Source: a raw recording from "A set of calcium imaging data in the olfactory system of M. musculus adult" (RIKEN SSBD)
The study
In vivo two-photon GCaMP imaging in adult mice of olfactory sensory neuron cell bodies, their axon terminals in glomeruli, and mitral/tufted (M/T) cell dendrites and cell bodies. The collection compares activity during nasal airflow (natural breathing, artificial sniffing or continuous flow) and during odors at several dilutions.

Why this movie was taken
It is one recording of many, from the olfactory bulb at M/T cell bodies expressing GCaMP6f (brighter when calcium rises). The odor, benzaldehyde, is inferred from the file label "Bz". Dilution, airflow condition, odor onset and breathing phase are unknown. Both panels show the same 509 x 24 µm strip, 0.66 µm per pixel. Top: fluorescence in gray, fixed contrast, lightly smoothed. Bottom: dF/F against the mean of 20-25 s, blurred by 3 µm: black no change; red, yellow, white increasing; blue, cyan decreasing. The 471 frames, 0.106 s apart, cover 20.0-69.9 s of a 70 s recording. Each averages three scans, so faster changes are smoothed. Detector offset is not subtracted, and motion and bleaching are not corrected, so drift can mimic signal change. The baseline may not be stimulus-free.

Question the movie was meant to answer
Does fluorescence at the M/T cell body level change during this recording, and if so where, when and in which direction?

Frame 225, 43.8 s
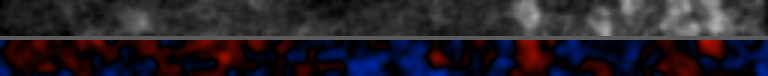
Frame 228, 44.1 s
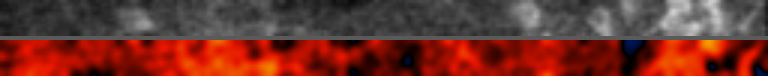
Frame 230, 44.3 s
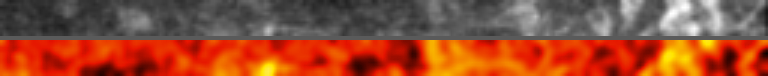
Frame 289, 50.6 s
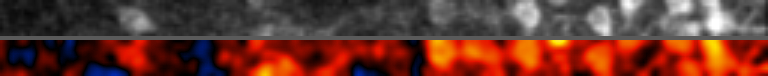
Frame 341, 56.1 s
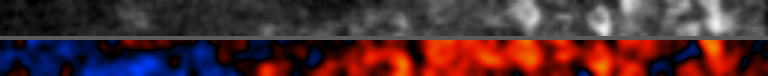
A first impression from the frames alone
Local decreases occur during the elevation, before the obvious depth change. From about 45.6 s a small mid-strip patch, and from 47.1 s fixed patches flanking the isolated soma, fall below baseline while that soma and most of the strip are raised. They recur in similar places at 48.5-51.3 s. The summary's statement that decreases follow loss of focus from 56 s therefore does not cover them. Surround inhibition of processes or unseen cells is possible, as are vessel dilation or hemoglobin absorption and slow drift.

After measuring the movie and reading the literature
Some faint bulb structures fade while neighbors brighten
While most of this strip of mouse olfactory bulb brightens, 6 of 30 spots that were visible beforehand lose more than half their contrast and 3 of those return, but only one, a thin process, clearly dims, so quieting of the cells is possible and not shown.

What counts against a broad claim comes first. Of 30 spots visible before the step at 44 s, 16 gain contrast during the elevation. Six lose more than half, three of the six return, and only one, the core of a thin process, also dims in absolute terms. The same test before the step finds no losses. Five of the six lie at the strip's lower edge, where slight movement matters most. One trial, one color channel and no stimulus record leave the cause untested.

The first reader's patches are nevertheless real. They stay in place, and their pattern repeats between halves of the period with r = 0.96. Their color is partly misleading: the mid-strip patch was already 6% below the early baseline by slow drift, and the right flank first rises by a third before settling near its earlier level. Only the left flank falls clearly below its recent level, by 5-6 points.

The useful fact is what lies under them. Images before and after show a ring-shaped cell body at the mid patch, a faint cell body near the right flank and a thin process at the left flank. Together they hold 68 of 106 below-baseline pixels at 47-51 s; 5,000 random placements gave at most 61, although I chose the structures after viewing. At the step the cell bodies fade to the level of their surround and the process loses about half its contrast; all three recover after 56 s. So 'neuropil' is better read as faint cells and a process.

Were they inhibited? For the process, about 60% likely. For both cell bodies, about 40%: their absolute signal does not fall at the step, and the mid cell's rises throughout. Brighter neuropil around unchanged cells would look similar. Against that, the sites follow the background fully in the sniff-like cycle yet rise less than predicted, and the mid cell briefly loses contrast between its own rim and interior. Gross movement is unlikely, since large cell bodies stay within 0.3 pixel and keep their shape; small tilt is not excluded.

The 'obvious depth change' at 56 s is doubtful. The isolated cell disappears while two large cells keep their shapes, and it partly returns; but other regions do change pattern, so refocusing is not excluded.

Odor at 44-56 s is inferred. Suppressed mitral and tufted cells are established; the nearest paper opened, PMC6597857, shows them in GCaMP6f cell bodies, and off-responses are also known. Left as new is one more example and a caution about faint cells in rising neuropil. The deciding test is repeated trials with a calcium-independent red marker.

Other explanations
1. Neuropil exclusion or dilution: unchanged structures are hidden by brighter surround. About 30%, the main rival. For: absolute signal does not fall at 5 of 6 sites; at (75,11), (119,10) and (127,11) a background share of only 0.36-0.54 of the surround rise would explain the values with no cell change. Against: that share would have to be negative at (30,11), (69,5) and (70,11): -2.17, -0.24, -0.45, though the absolute falls at the last two are weak (z = -1.8, -2.2). The sniff-cycle slopes above 1 may include each cell's own modulation, so they do not exclude it.

2. Movement at 44 s, reversed at 56 s. About 10%. Against: somata 46, 176 and 200 shift at most 0.3 pixel (0.6 um) over 44-55.5 s; 176 and 200 keep r = 0.99 with the pre-step image; blurring the pre-step image does not reproduce sites 68 or 120 (r at most 0.39). For: 5 of 6 lost peaks are at the lower edge, where a small shift or tilt matters most; registration of 176/200 was worst at 44-44.6 s (residual 0.107); no axial data.

3. Vessel dilation or hemoglobin. A few percent. Sites are soma- or process-shaped and contrast falls within about 1 s, but there is no vascular dye.

4. Slow drift and baseline choice. Explains the sign at the mid patch (already -6%) and most of the right-flank patch, and part of the process's fall. It does not explain the step-locked contrast loss: 0 of 30 in the pre-step control.

5. Cycle noise: rejected.

The 'obvious depth change' from 56 s is doubtful but not excluded. Soma 46 loses contrast (222 to 23) while 176 and 200 keep r = 0.98-0.99, and it partly returns by 60-66 s (58 against 138 before; pattern r = 0.92). Against me: local patterns at 140-160 and 215-245 do change after 57 s (r = 0.60-0.74 and 0.82-0.87), and the fit for soma 46 at 57-60 s was poor. Post-stimulus suppression about 65%.

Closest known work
Nearest: PMC6597857 (opened, passages). GCaMP6f in M/T somata with artificial inhalation in anesthetized mice; odor-evoked suppression in 8 of 93 mitral and 5 of 240 superficial tufted cell-odor responses, detectable only when ongoing activity is high; it cites reports that about a third of M/T cells are suppressed. Same: suppressed M/T somata beside others. Differs: 0.25 Hz inhalation, averaged trials; no contrast loss with post-stimulus brightening in the passages read. Left as new: only this example, and the caution that faint structures can vanish into rising neuropil.

PMC8059884 (opened, passages): suppressive M/T calcium responses nearly always with reduced glutamate signal; weak suppressive glutamate signals on lateral dendrites. Differs: glomeruli and dendrites.

PMC11908152 (opened, passages): excited and suppressed M/T glomeruli in one field, GCaMP6f. Differs: glomeruli, not somata.

PMC4219419 (opened, passages): varied slow mitral responses to long odors and occasional off-responses. Differs: no contrast loss described in the passages read.

PMC5719977 and PMC3610170, both opened, passages: adaptation to background odor, and state-dependent M/T activity; related only.
PMC6367436 and PMC6175855: search results only, not opened.

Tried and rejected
Taking 'below zero' at face value: the mid patch is not below its own 37-43 s level. Patch size against drift: not decisive. Chance by area (3.8 pixels) was too easy a null because pixels are correlated; replaced by random placement. Modulation amplitude per patch: no clear separation from the strip mean. A first nucleus mask for soma 120 fell at the cell edge and was replaced. Registration of 176/200 at 68-70 s and of soma 46 at 57-60 and 68-70 s fitted poorly and was not used. Black clipping is negligible (0.07% before, 0% during); no duplicated frames.

Could processing have made it? It is a single optical section, not a projection. Three-scan averaging is far faster than the 12 s effect. The 3 um blur affects the color panel; the contrast was measured on the gray panel, which has its own light smoothing. The 24 um strip cuts structures at its edge, and out-of-focus neuropil is mixed in; these two could have contributed. The baseline choice did produce the mid patch's blue color.

